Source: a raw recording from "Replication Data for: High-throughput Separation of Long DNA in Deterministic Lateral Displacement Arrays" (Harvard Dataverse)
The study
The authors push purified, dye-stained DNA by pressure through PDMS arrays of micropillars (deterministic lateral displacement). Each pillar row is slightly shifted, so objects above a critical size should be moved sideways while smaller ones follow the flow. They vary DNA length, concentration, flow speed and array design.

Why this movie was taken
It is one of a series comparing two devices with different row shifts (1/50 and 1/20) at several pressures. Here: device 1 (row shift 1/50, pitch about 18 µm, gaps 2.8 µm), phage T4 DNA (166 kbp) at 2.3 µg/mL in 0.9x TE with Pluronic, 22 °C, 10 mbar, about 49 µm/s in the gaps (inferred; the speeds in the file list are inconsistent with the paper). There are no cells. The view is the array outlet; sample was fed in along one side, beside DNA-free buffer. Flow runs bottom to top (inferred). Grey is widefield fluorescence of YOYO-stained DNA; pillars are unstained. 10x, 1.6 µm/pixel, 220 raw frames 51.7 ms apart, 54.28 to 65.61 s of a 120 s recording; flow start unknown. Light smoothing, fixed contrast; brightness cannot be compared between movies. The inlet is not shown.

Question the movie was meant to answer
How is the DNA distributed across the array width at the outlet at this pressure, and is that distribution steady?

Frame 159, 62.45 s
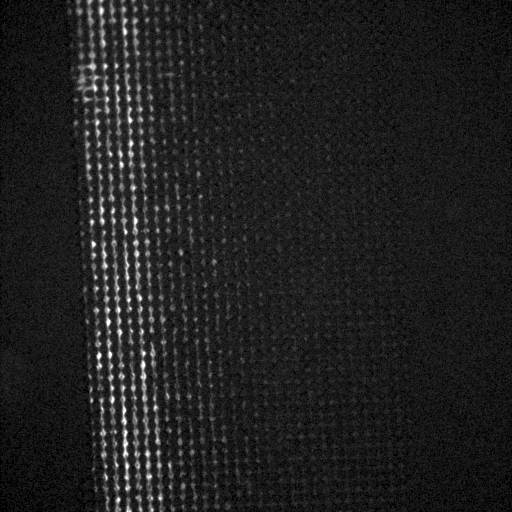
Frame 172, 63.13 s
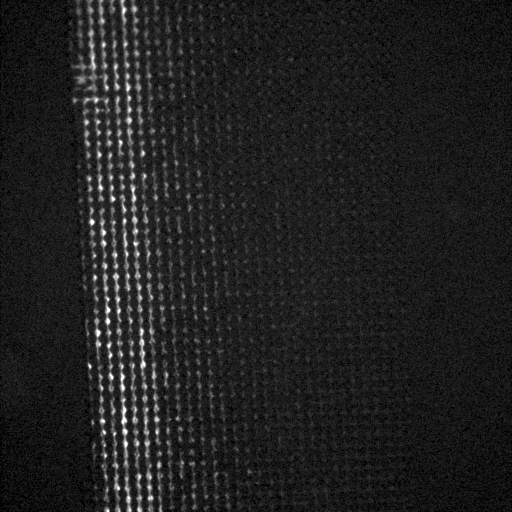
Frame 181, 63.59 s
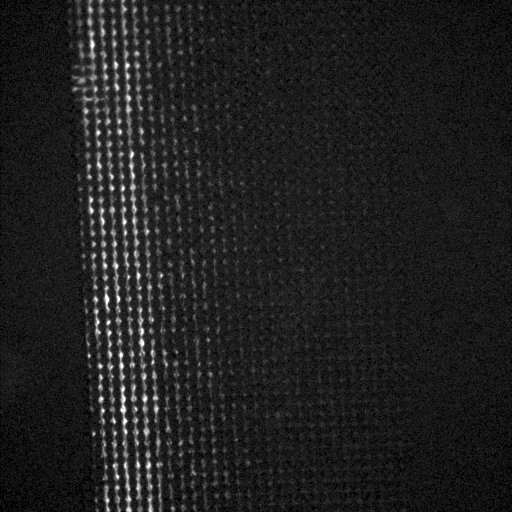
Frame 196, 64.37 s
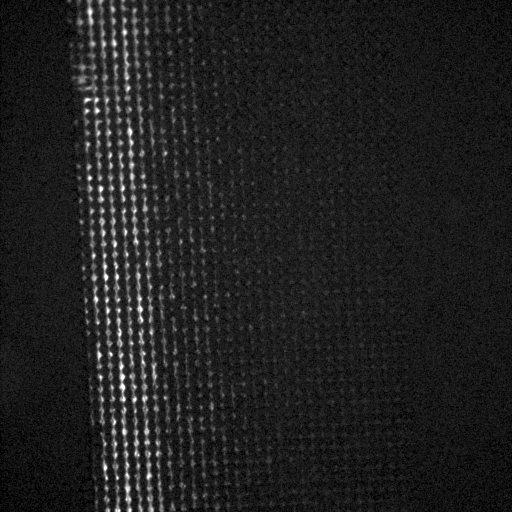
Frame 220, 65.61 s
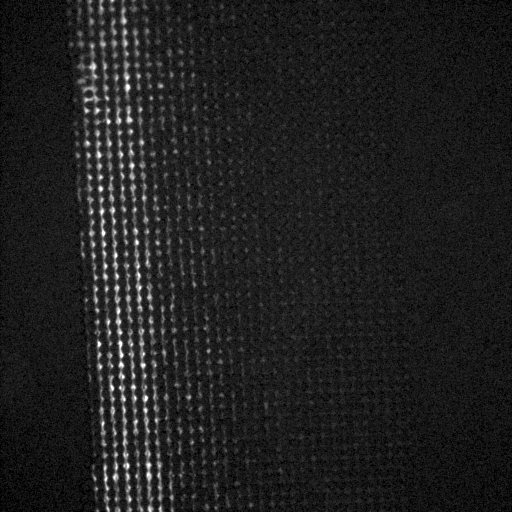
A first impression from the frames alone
The main detour site moves upstream of the plug and ends as a bridge that holds DNA for over a second. Seen: early in the clip (54.3-57 s) the strongest crosswise strands lie on the rows beside the plug. From about 62.5 s the rung about two rows upstream becomes dominant. It is a strand over several lanes at 63.13 s, a short bright bridge from about 64.4 s, and part of a ring at the end. It stays on its row while free DNA would pass three rows or more. The same row was bright briefly at 58.5 and 61 s, so this may be intermittent switching and not a trend. Inference: DNA is draped over or entangled round this pillar, with arriving DNA adding to it. This could be an early step by which one plugged gap recruits a second obstruction upstream. Clogs are known to disturb streamlines in such arrays, but the movie does not show whether this one grows.

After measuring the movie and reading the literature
DNA flows slowly around a blocked gap
A bright bridge of DNA that appears to hang on a pillar upstream of a blocked gap is better explained as a dense batch of DNA drifting slowly sideways through the detour around the block.

First, what could not be tested: whether the upstream bridge grows after the clip, the water flow itself, and single molecules. The last event is one event, partly saturated and cut off.

A gap near the outlet of this sorting array is blocked by a bright body that hardly changes. The DNA lane that runs into it turns sideways through the spaces between pillar rows; these stretches are the 'rungs'. The first reader saw the main rung move upstream and end as a bridge holding DNA, perhaps draped round a pillar.

The late bridge is real. The rung two rows upstream rises from a mean of 70 grey to 122 and stays bright for the final 22 frames, at least 1.1 s, against at most 4 frames on control rungs. The one-way trend is not: this rung leads only at frames 81-88 and between 200 and 218, while the rungs beside the plug dim and recover.

The bridge is crossed by moving DNA. Eight brightness peaks enter it; six could be traced and all six slide inward, including the last. On the neighbouring rung 7 of 7 do. At 50 mbar, beside the same plug, 9 of 11 and 10 of 11 traced events move inward (two went backwards, one showed no lag). A synthetic held brightening gave no lag. Crosswise speed is 11-20 um/s, against about 50 in open lanes, and rises threefold at 50 mbar as the lanes rise 3.5- to 4.2-fold. That is expected of flow, not of a snag.

Why slow? DNA in the blocked lane takes about 7 frames per row far upstream and roughly 20 beside the plug; the neighbouring lane does not slow. The rung follows lane brightness at its own row by 11 frames (r 0.68, p<0.002). A dense parcel in slow water is the best reading of the long stay; that cause is inferred.

Against this: the last bridge is still at 67-89% of its peak at the clip end and fades almost together along its outer half; the lags between separate rungs, and several lane-to-rung lags, are not significant. So how DNA is shared between rungs is not fully explained, and a few trapped molecules cannot be excluded.

No static second body lies at that pillar in 0 of 3 other device-1 movies that show the plug - that is, none was found; those files are probably earlier, so later growth is untested.

The source text I read does not describe a plug. Stagnant zones, retention and neighbour clogging are known elsewhere. This is an ordinary detour round a blocked gap.

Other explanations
1. DNA draped or entangled round the pillar and accreting (the reader's inference), about 5%. For: at least 1.1 s on one row; unusual brightness; the last bridge still at 67-89% of peak at the clip end. Against: 6 of 6 traced events move inward, including this one; the rung falls to near control level between events (5th percentile 20 grey above background, plug 76); speed rises with pressure. An inward-moving rise alone could also come from a filling strand, and a few trapped molecules under a moving stream are not excluded at 1.6 um/pixel.

2. Early recruitment of a second obstruction, about 2%. Against: a static body at this pillar in 0 of 3 other device-1 movies although the plug is in all of them. File numbers suggest those were taken earlier (inference), so they test persistence of the plug and not later growth, which is untested.

3. Intermittent elastic switching of the detour, about 5%. For: y-99 rung anticorrelated with y-77 and y-88 at zero lag (r -0.43, -0.26); the lag between them is not significant, so delayed arrival does not fully account for it. Against: dilute sample, slow flow.

4. Imaging artefact, below 1%. Against: drift 0.04 px or less, normal frame differences; saturation clips only the brightest pixels.

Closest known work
Nearest opened: PMC10893274 (passages read): DNA in pillar arrays, growth and shedding of DNA in stagnant zones, polymers stuck at pillar trailing edges, path switching. Differs: elastic instability at high concentration and speed, no plugged gap. What is left as new is only the instance: a slow detour round one plug in a dilute sorting array.
- PMC9611613 (source, read in part): same movies; outlet distributions only.
- PMC10203338 (abstract and introduction passages read): direct imaging of polymer clogging, unclogging and retention in a PDMS micromodel. Differs: synthetic polymer.
- PMC5890277 (passages read): clogged pores recruiting neighbours through a filter cake. Differs: colloids; growth, not seen here.
- PMC6102238, PMC6780283, PMC12369462 (openings only): clog cross-talk, polymer retention in stagnant zones, dendrite clogging.
No paper on DNA detouring round a plugged gap in such an array appeared in eight searches.

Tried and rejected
- Permanent relocation of the detour site: rejected, rungs alternate.
- Stationary strand: not favoured, x-time plots, lag against position and event tracing.
- Lag between separate rungs as the driver: not significant.
- Distant supply (lane row 6) as predictor: weak, r 0.42 at lag 43.
- More DNA in lane 2 late: modest, 105 to 130 grey, not enough alone for the brightness.
- Static second body in other device-1 movies: 0 of 3.
- Projection, averaging, excerpting: the moving parcels are in raw consecutive frames, not only averages. The widefield 10x view projects depth, so strands at different heights would merge. The 'upstream trend' is partly a product of the 11 s excerpt, which ends during the brightest event.

